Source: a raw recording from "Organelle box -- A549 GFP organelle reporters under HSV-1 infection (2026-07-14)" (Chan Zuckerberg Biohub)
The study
Live A549 human lung adenocarcinoma cells, each well carrying one GFP-tagged organelle marker (six in all), are left uninfected or infected with mCherry-tagged herpes simplex virus 1 (HSV-1) at MOI 3 and imaged every 3 h on a spinning-disk confocal.

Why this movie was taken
It is one of 32 infected fields (wells C4, D4) for the MAP1LC3B marker; 18 uninfected fields (A4, B4) are the control. It was not chosen for what it shows and may be uneventful. This field is in infected well C4. Top left: GFP-MAP1LC3B, marker for autophagosomes, maximum projection that may not span the whole cell depth. Top right: label-free phase, one plane. Bottom left: viral mCherry, which fills infected cells, one plane. Bottom right: Hoechst (DNA), one plane. Six frames at 0, 3, 6, 9, 12 and 15 h after virus addition; 0.351 µm per pixel. Fluorescence is reduced in size, with gamma 0.7 and fixed contrast; the brightest parts can saturate. Bleaching, drift and focus are uncorrected. Cells can move, divide or detach unseen between frames. Fields of one well may overlap.

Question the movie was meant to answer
Do the MAP1LC3B signal, cell shape, viral mCherry and nuclear DNA stain change over 15 h after virus addition, and if so, when and in which cells?

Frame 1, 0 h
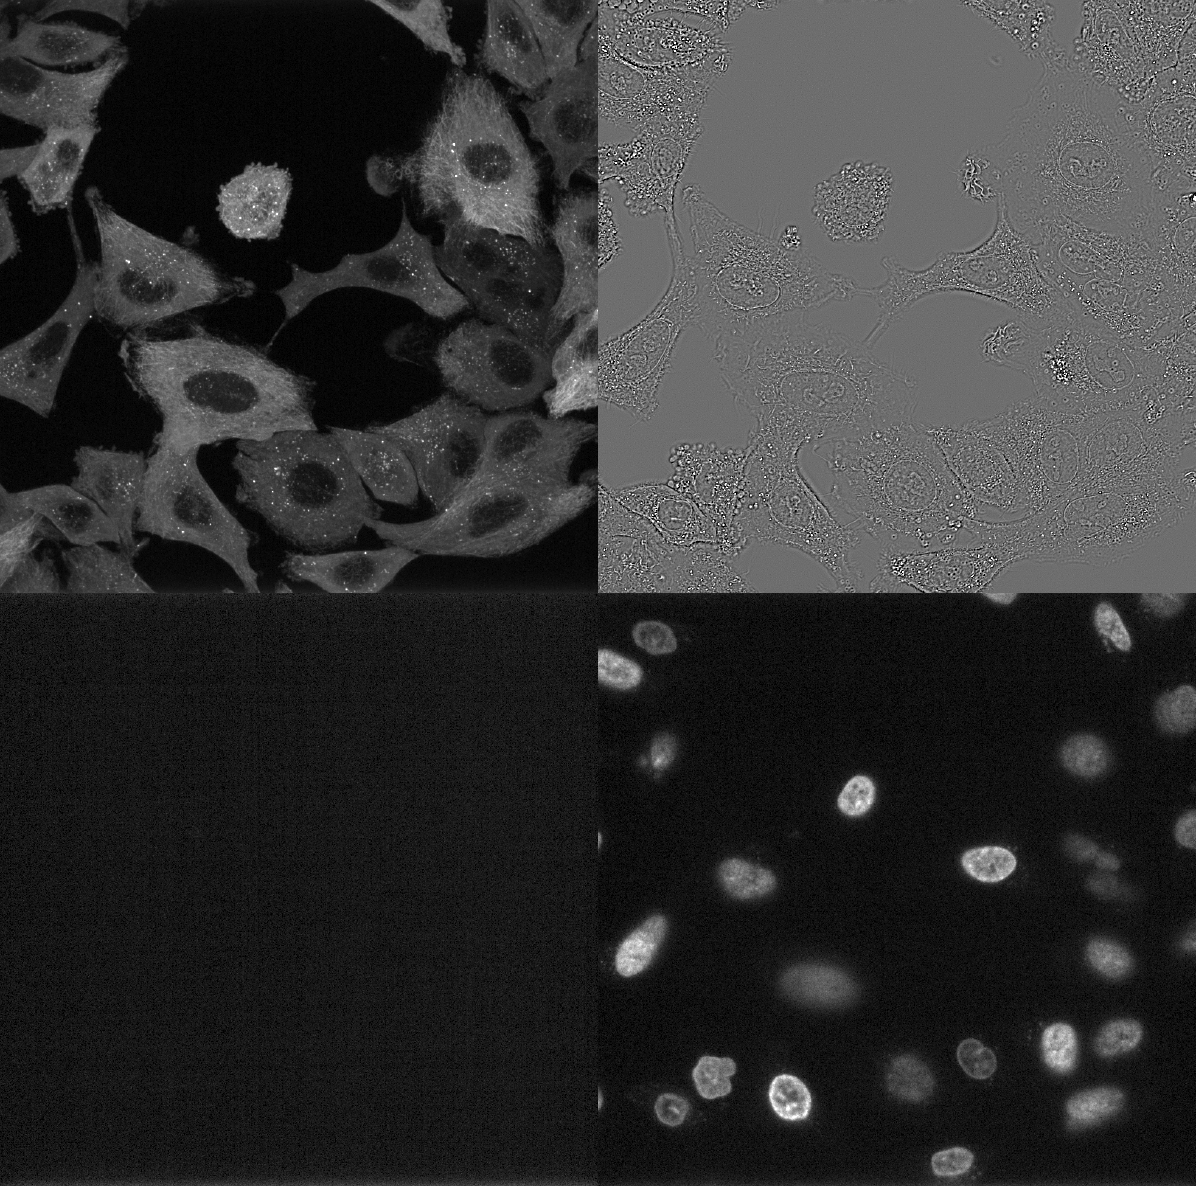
These A549 lung epithelial cells are at the starting point of infection, still running basal autophagy with no sign of viral gene expression. MAP1LC3B normally sits in a soluble pool; when a phagophore forms, it is joined to phosphatidylethanolamine and stays on the membrane until the autophagosome fuses with a lysosome. Both pools are visible here: a diffuse cytoplasmic haze, weaker in the nuclei, and scattered puncta that vary in number between neighbours and are probably autophagosomes or autolysosomes. Puncta alone cannot separate faster formation from slower clearance. In several spread cells the marker also traces fine filaments, consistent with LC3's known binding to microtubules.

HSV-1 delivers its DNA to the nucleus, and in other work it builds replication compartments that displace host chromatin. In other cell types it often stimulates autophagy early, and its ICP34.5 protein can then block it through Beclin 1 in neurons and fibroblasts, though not in corneal epithelial cells (PMC9655901), so the outcome in A549 cells is open. The experiment asks whether those conflicting pressures alter LC3.

For now the mCherry panel is at background, as expected before viral proteins accumulate. Most cells are flat and adherent with oval, textured nuclei. One isolated cell is compact and rough-surfaced, with concentrated LC3 signal, probably partly because it is thicker; its intact nucleus shows no condensed mitotic chromosomes. Since this precedes any expected viral effect, it is probably poorly spread or stressed independently of infection.

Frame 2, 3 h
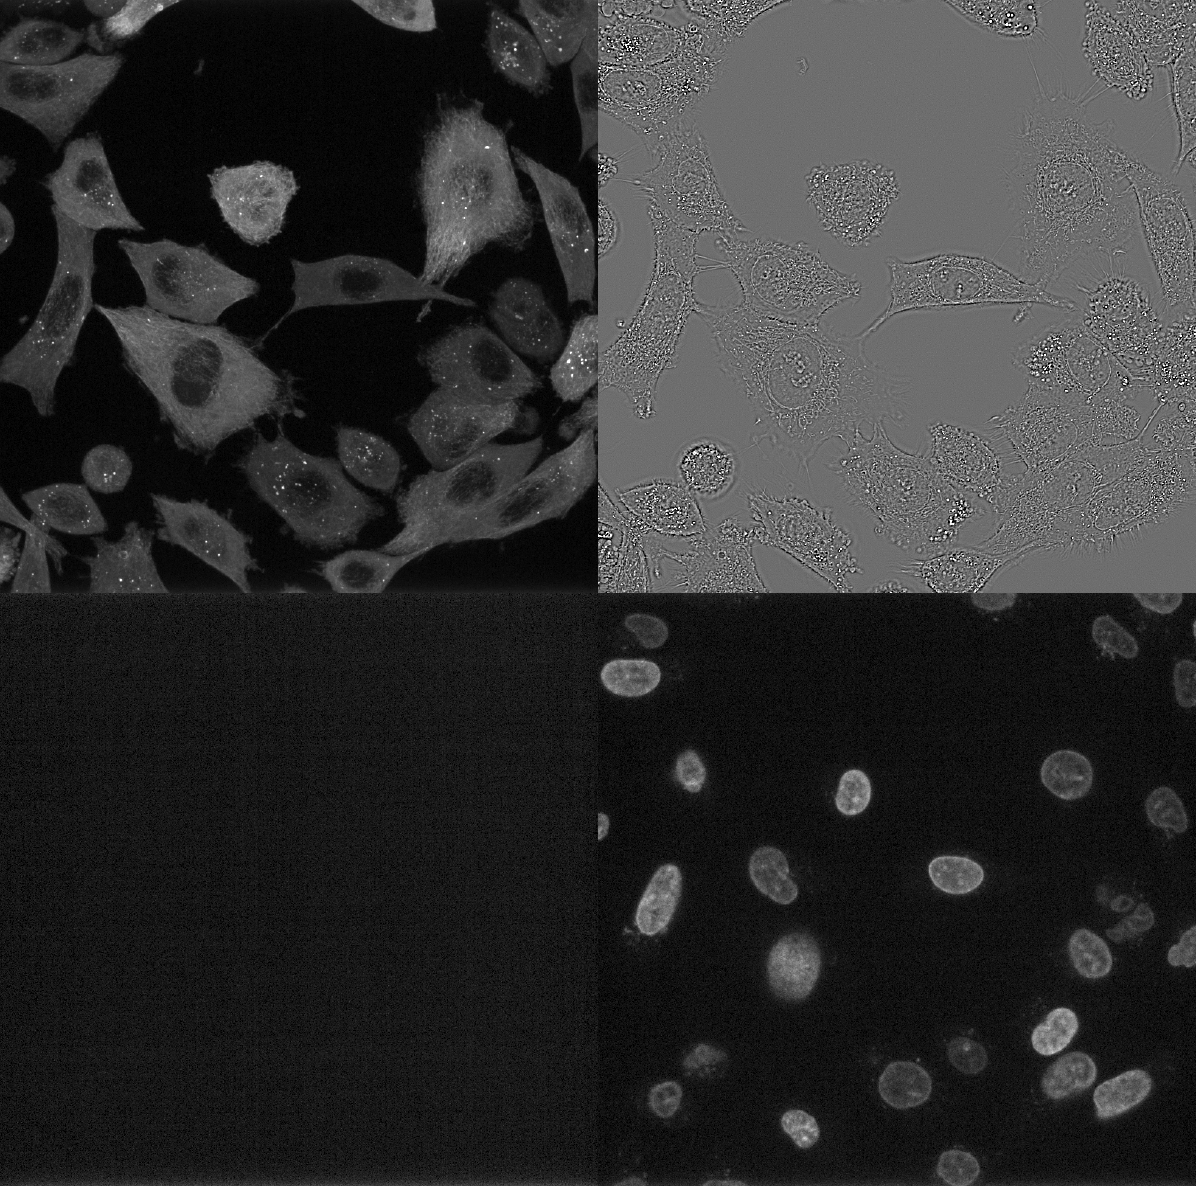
The cells are beginning to lose spread area while viral mCherry remains at background. At 3 h, HSV-1 in other work is usually in immediate-early to early gene expression, so absent reporter does not mean absent infection. The cells now cover about 17% less area than at 0 h, whereas cells in three uninfected fields spread to cover about 17% more, so the retraction is probably an early effect of virus exposure rather than ordinary A549 motility. The large central cell shows it: it has reoriented and pulled away from its lower neighbour, leaving thin processes at its edge.

LC3 shows no shared rise; puncta become somewhat fewer, as they also do in the uninfected fields. One cell below the central one has coarser puncta clustered near its nucleus, possibly through fusion or dynein-driven transport, while others keep few or scattered puncta.

The isolated compact cell has spread slightly, with more filamentous LC3, favouring poor spreading over dying. A cell at lower left has rounded up, holding a few bright puncta. Its dim, irregular DNA fits mitosis, stress or detachment, and lies probably out of focus. Nuclear rims look sharper elsewhere, but they sharpen equally in uninfected cells over these hours, so this is focus rather than chromatin remodelling.

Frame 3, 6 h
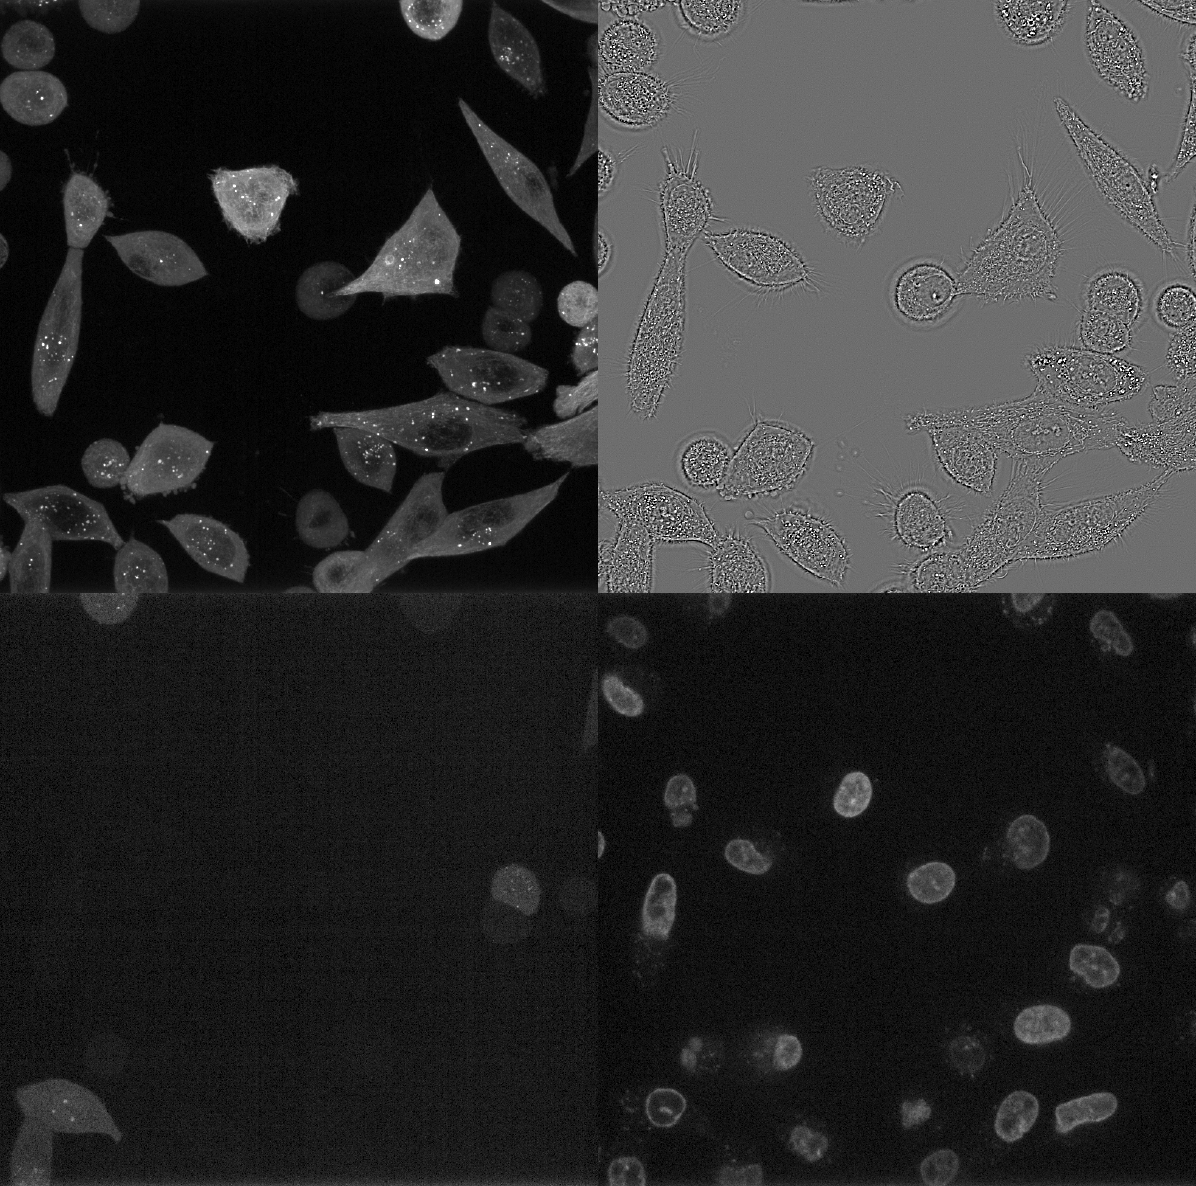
The cells are now expressing viral genes at a detectable level, and most are losing their spread shape. mCherry rises unevenly, strongest in a still-flat cell at lower left, its neighbour below, a cell at the top edge and one member of a rounded pair at right, which is several times brighter than its partner. In the flat cell, the nucleus is about a third larger in section than at 3 h, with a bright DNA rim around a cleared interior, consistent with replication compartments pushing chromatin outward; one focal plane cannot prove this. Inside that nucleus mCherry already forms a few bright foci, with finer speckles in the other bright cells, so the tagged protein probably gathers at early viral nuclear sites.

Retraction is broader than the reporter. Many mCherry-negative cells narrow or round, including the former spindle-shaped cell, now a smooth sphere, and leave retraction fibres, probably as their cytoskeleton and adhesions reorganise. The cells cover about 44% less area than at 0 h with no loss of nuclei, while uninfected cells in three other fields cover about 25% more, so culture time and imaging alone do not explain it. The reporter probably lags behind early viral effects.

LC3 puncta are more conspicuous in several retracting cells, including the still-negative compact one. Their total signal is above the 0 h level while it falls in the uninfected fields, so puncta accumulate; more autophagosomes or slower clearance could explain this, with thicker cells contributing. The lower-left cell rounded at 3 h remains round, now faintly mCherry-positive, making ordinary mitosis less likely.

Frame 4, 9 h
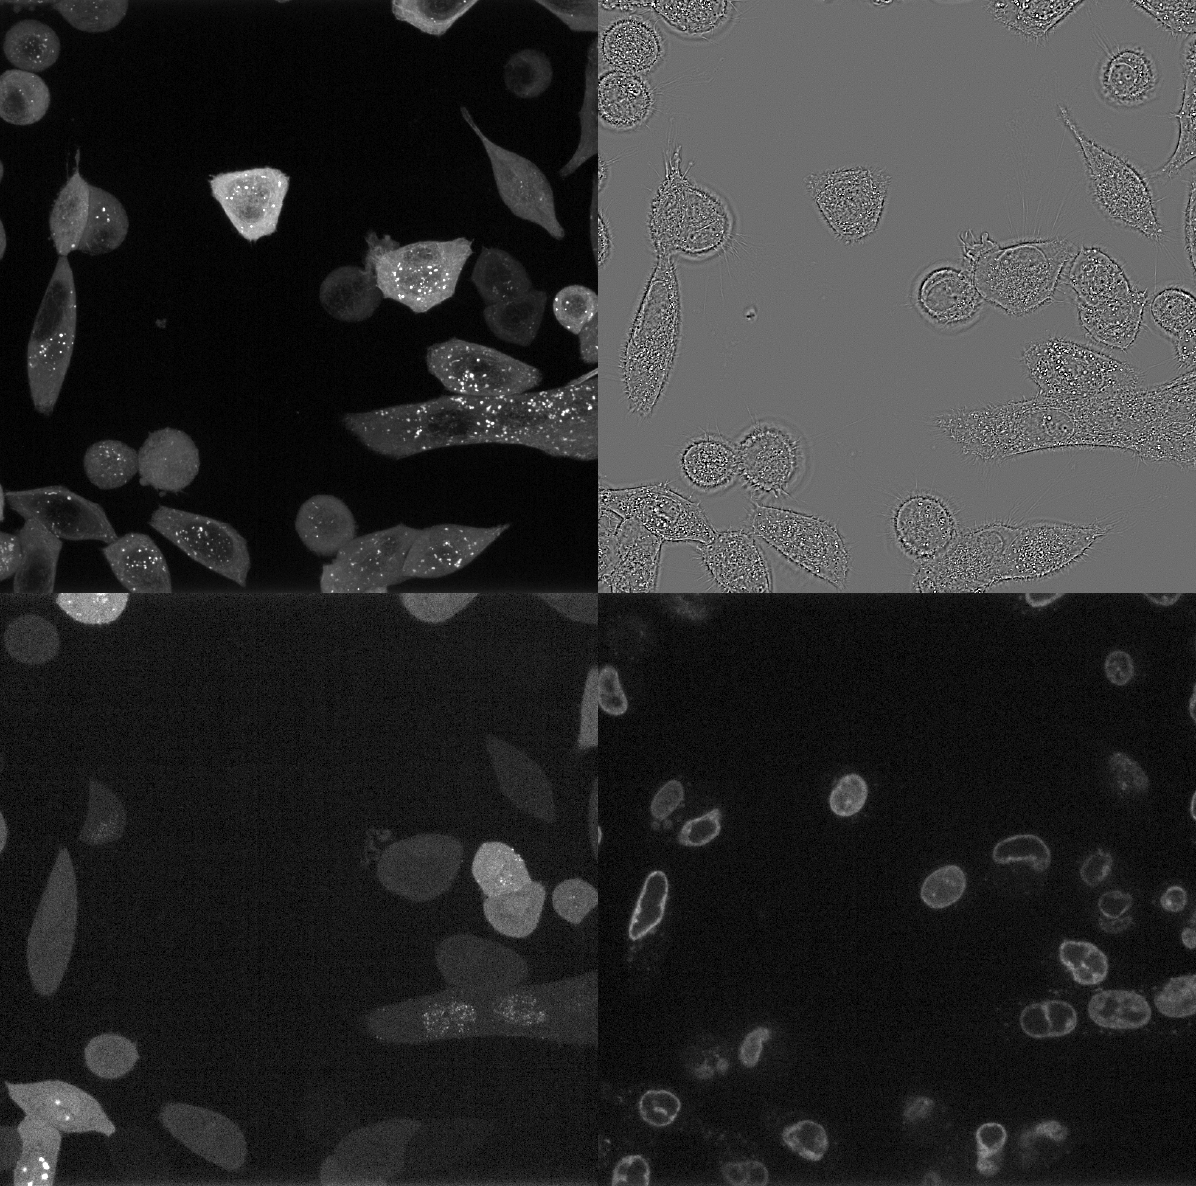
Infection has now moved into overt viral gene expression across about three quarters of the cell area, with nuclei being remodelled alongside it. Several cells that were mCherry-negative at 6 h now carry reporter. In the elongated cell at left and in the central cell, which was probably the large spread cell beside the spindle-shaped one at 0-3 h, DNA has moved to a rim or crescent around a cleared interior. Nearly half of measurable nuclei here show such rims against few in uninfected fields, which strengthens the replication-compartment reading; in other work chromatin moves outward as those compartments enlarge (PMC6832731). In the brightest lower-left cells the nuclear mCherry foci brighten, possibly sites of viral replication or assembly, though the tagged protein is not stated.

The long cell, its right neighbour and probably the small cell beneath now form one apparent body with three nuclei, two speckled with mCherry; fusion is plausible, overlap not excluded.

LC3 puncta increase sharply there and in the retracted central cell. Across the field their total signal is about double that at 0 h, although the cells cover half the area, while in uninfected fields it falls; autophagosomes therefore accumulate with infection. Yet puncta are sparse in the bright right-hand pair and have dwindled in the bright lower-left flat cell. An early rise followed by viral suppression could explain this, but flux is unmeasured. The isolated compact cell stays mCherry-negative with an intact nucleus and many puncta, so puncta do not track the reporter cell by cell.

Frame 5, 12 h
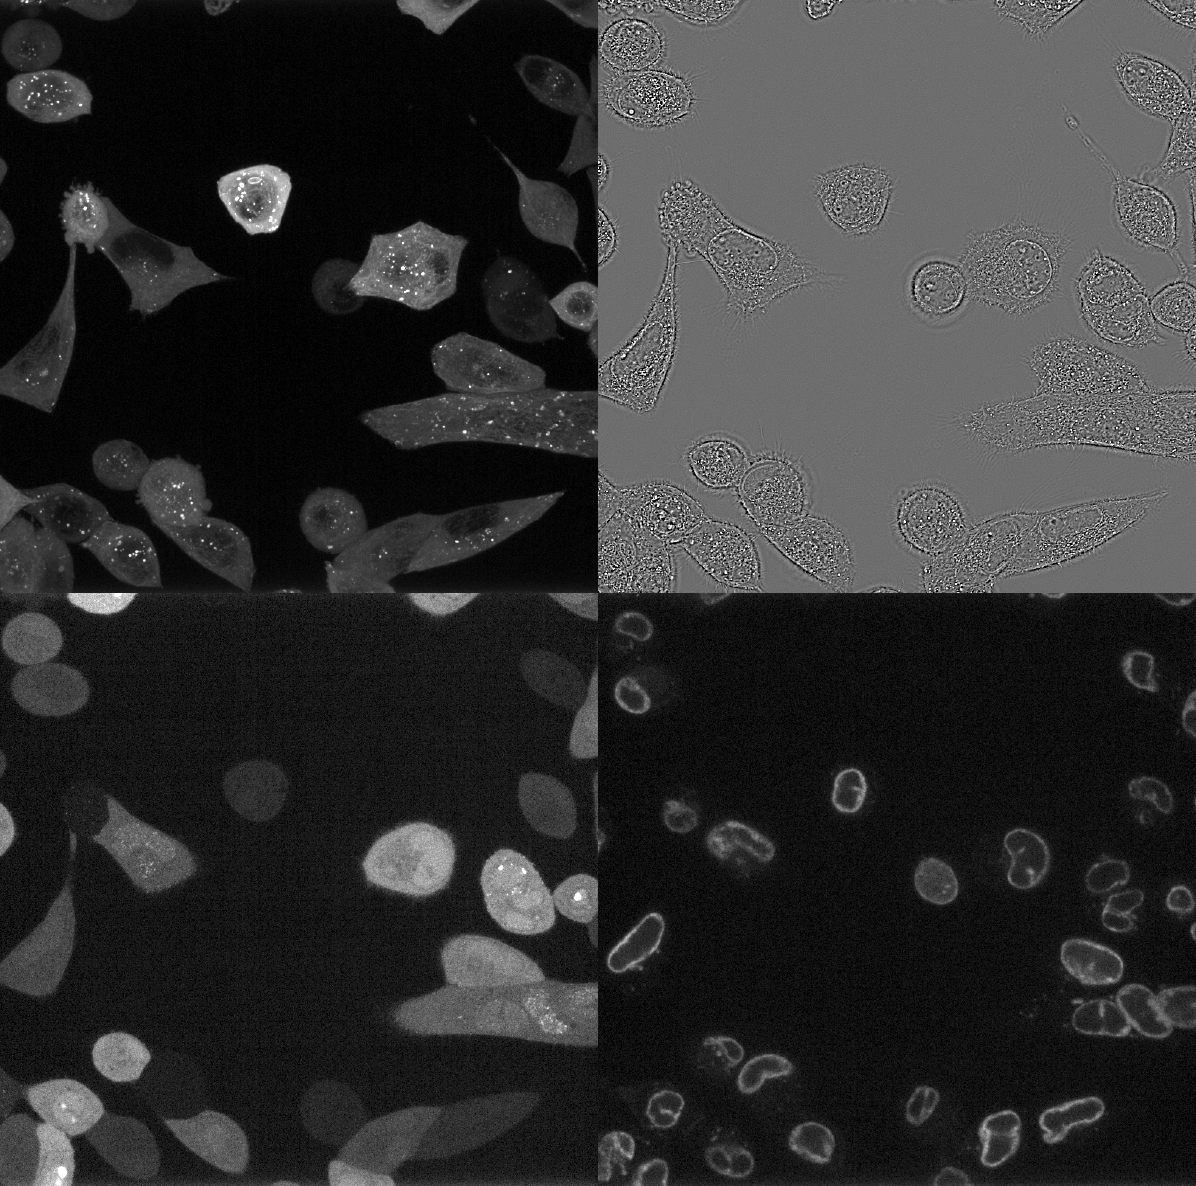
Infection has become nearly field-wide and nuclear remodelling has caught up with it: most nuclei are now rims or kidney shapes around cleared interiors. mCherry rises steeply in the central cell, where it is already about 1.4 times denser in the DNA-cleared nuclear interior than in the cytoplasm, linking that space to viral products. The isolated compact cell turns faintly positive just as its DNA shifts to a rim, so its earlier puncta no longer count as a clear uninfected example. Its LC3 coarsens too, with clumps and a ring 4-5 µm long, probably LC3 on the membrane of a large vacuole. A round cell beside the central one remains mCherry-negative with evenly filled DNA, making the contrast with positive neighbours stronger.

LC3 falls in the long multinucleate body, where puncta are fewer and dimmer while its nuclei have drawn together; the central and upper-left cells keep or gain puncta. Viral restraint of autophagy or faster clearance could each explain that loss. The bright right-hand pair now shares one outline around several nuclei, and the mCherry step between its two members has nearly vanished; fusion would do this, as would both members reaching similar expression.

Rounding is partly reversible: mCherry-positive cells at left and upper left have re-spread, while a neighbour with only a trace of reporter contracts into a spiky, LC3-dense body, probably stressed or at the start of its own viral expression. A round cell at lower left carries a similar trace.

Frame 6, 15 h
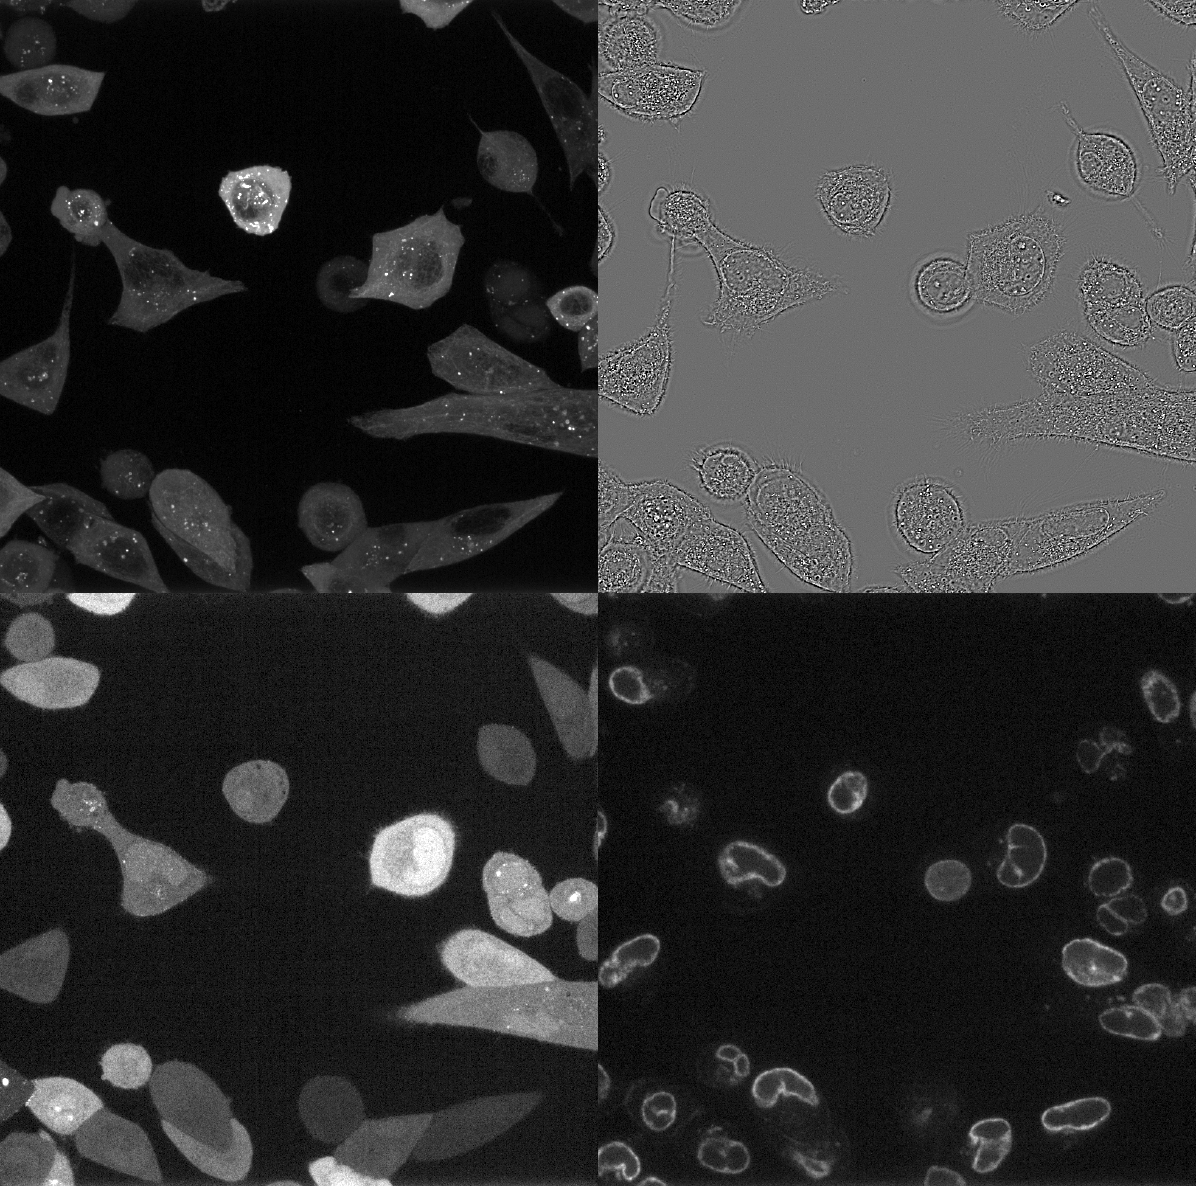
Infection is now entering its late phase, and LC3 puncta decline in cells that kept them longest. The central and upper-left cells lose most of their puncta as mCherry rises, consistent with delayed viral restraint of autophagy or faster clearance. Bleaching fits poorly: total LC3 signal has roughly halved here since 0 h but does not decline comparably in uninfected fields. Viral shutoff of host protein synthesis, known from other work, or thicker cells extending beyond the projection could also lower it. The compact cell is the exception, staying LC3-bright: its ring and clumps give way to irregular patches while mCherry rises and a few dark, vacuole-like spots appear in its cytoplasm. LC3 therefore does not follow one course in all infected cells.

In the central cell, mCherry remains concentrated in the DNA-cleared nuclear interior as the whole cell brightens, keeping that space tied to viral replication or assembly.

The contracted neighbour, which held only a trace at 12 h, now matches the adjacent positive cell's mCherry and joins it by a broad neck. Fusion and cytoplasmic mixing are plausible, but its own infection could suffice: the unconnected compact cell also rose steeply over the same 3 h, and the contracted cell's diffuse LC3 is still brighter than its partner's. The bright right-hand pair pinches into two lobes again while its mCherry stays even. Below, another cell that carried only a trace re-spreads and turns clearly positive. The round cell beside the central one still lacks reporter and keeps evenly filled DNA.

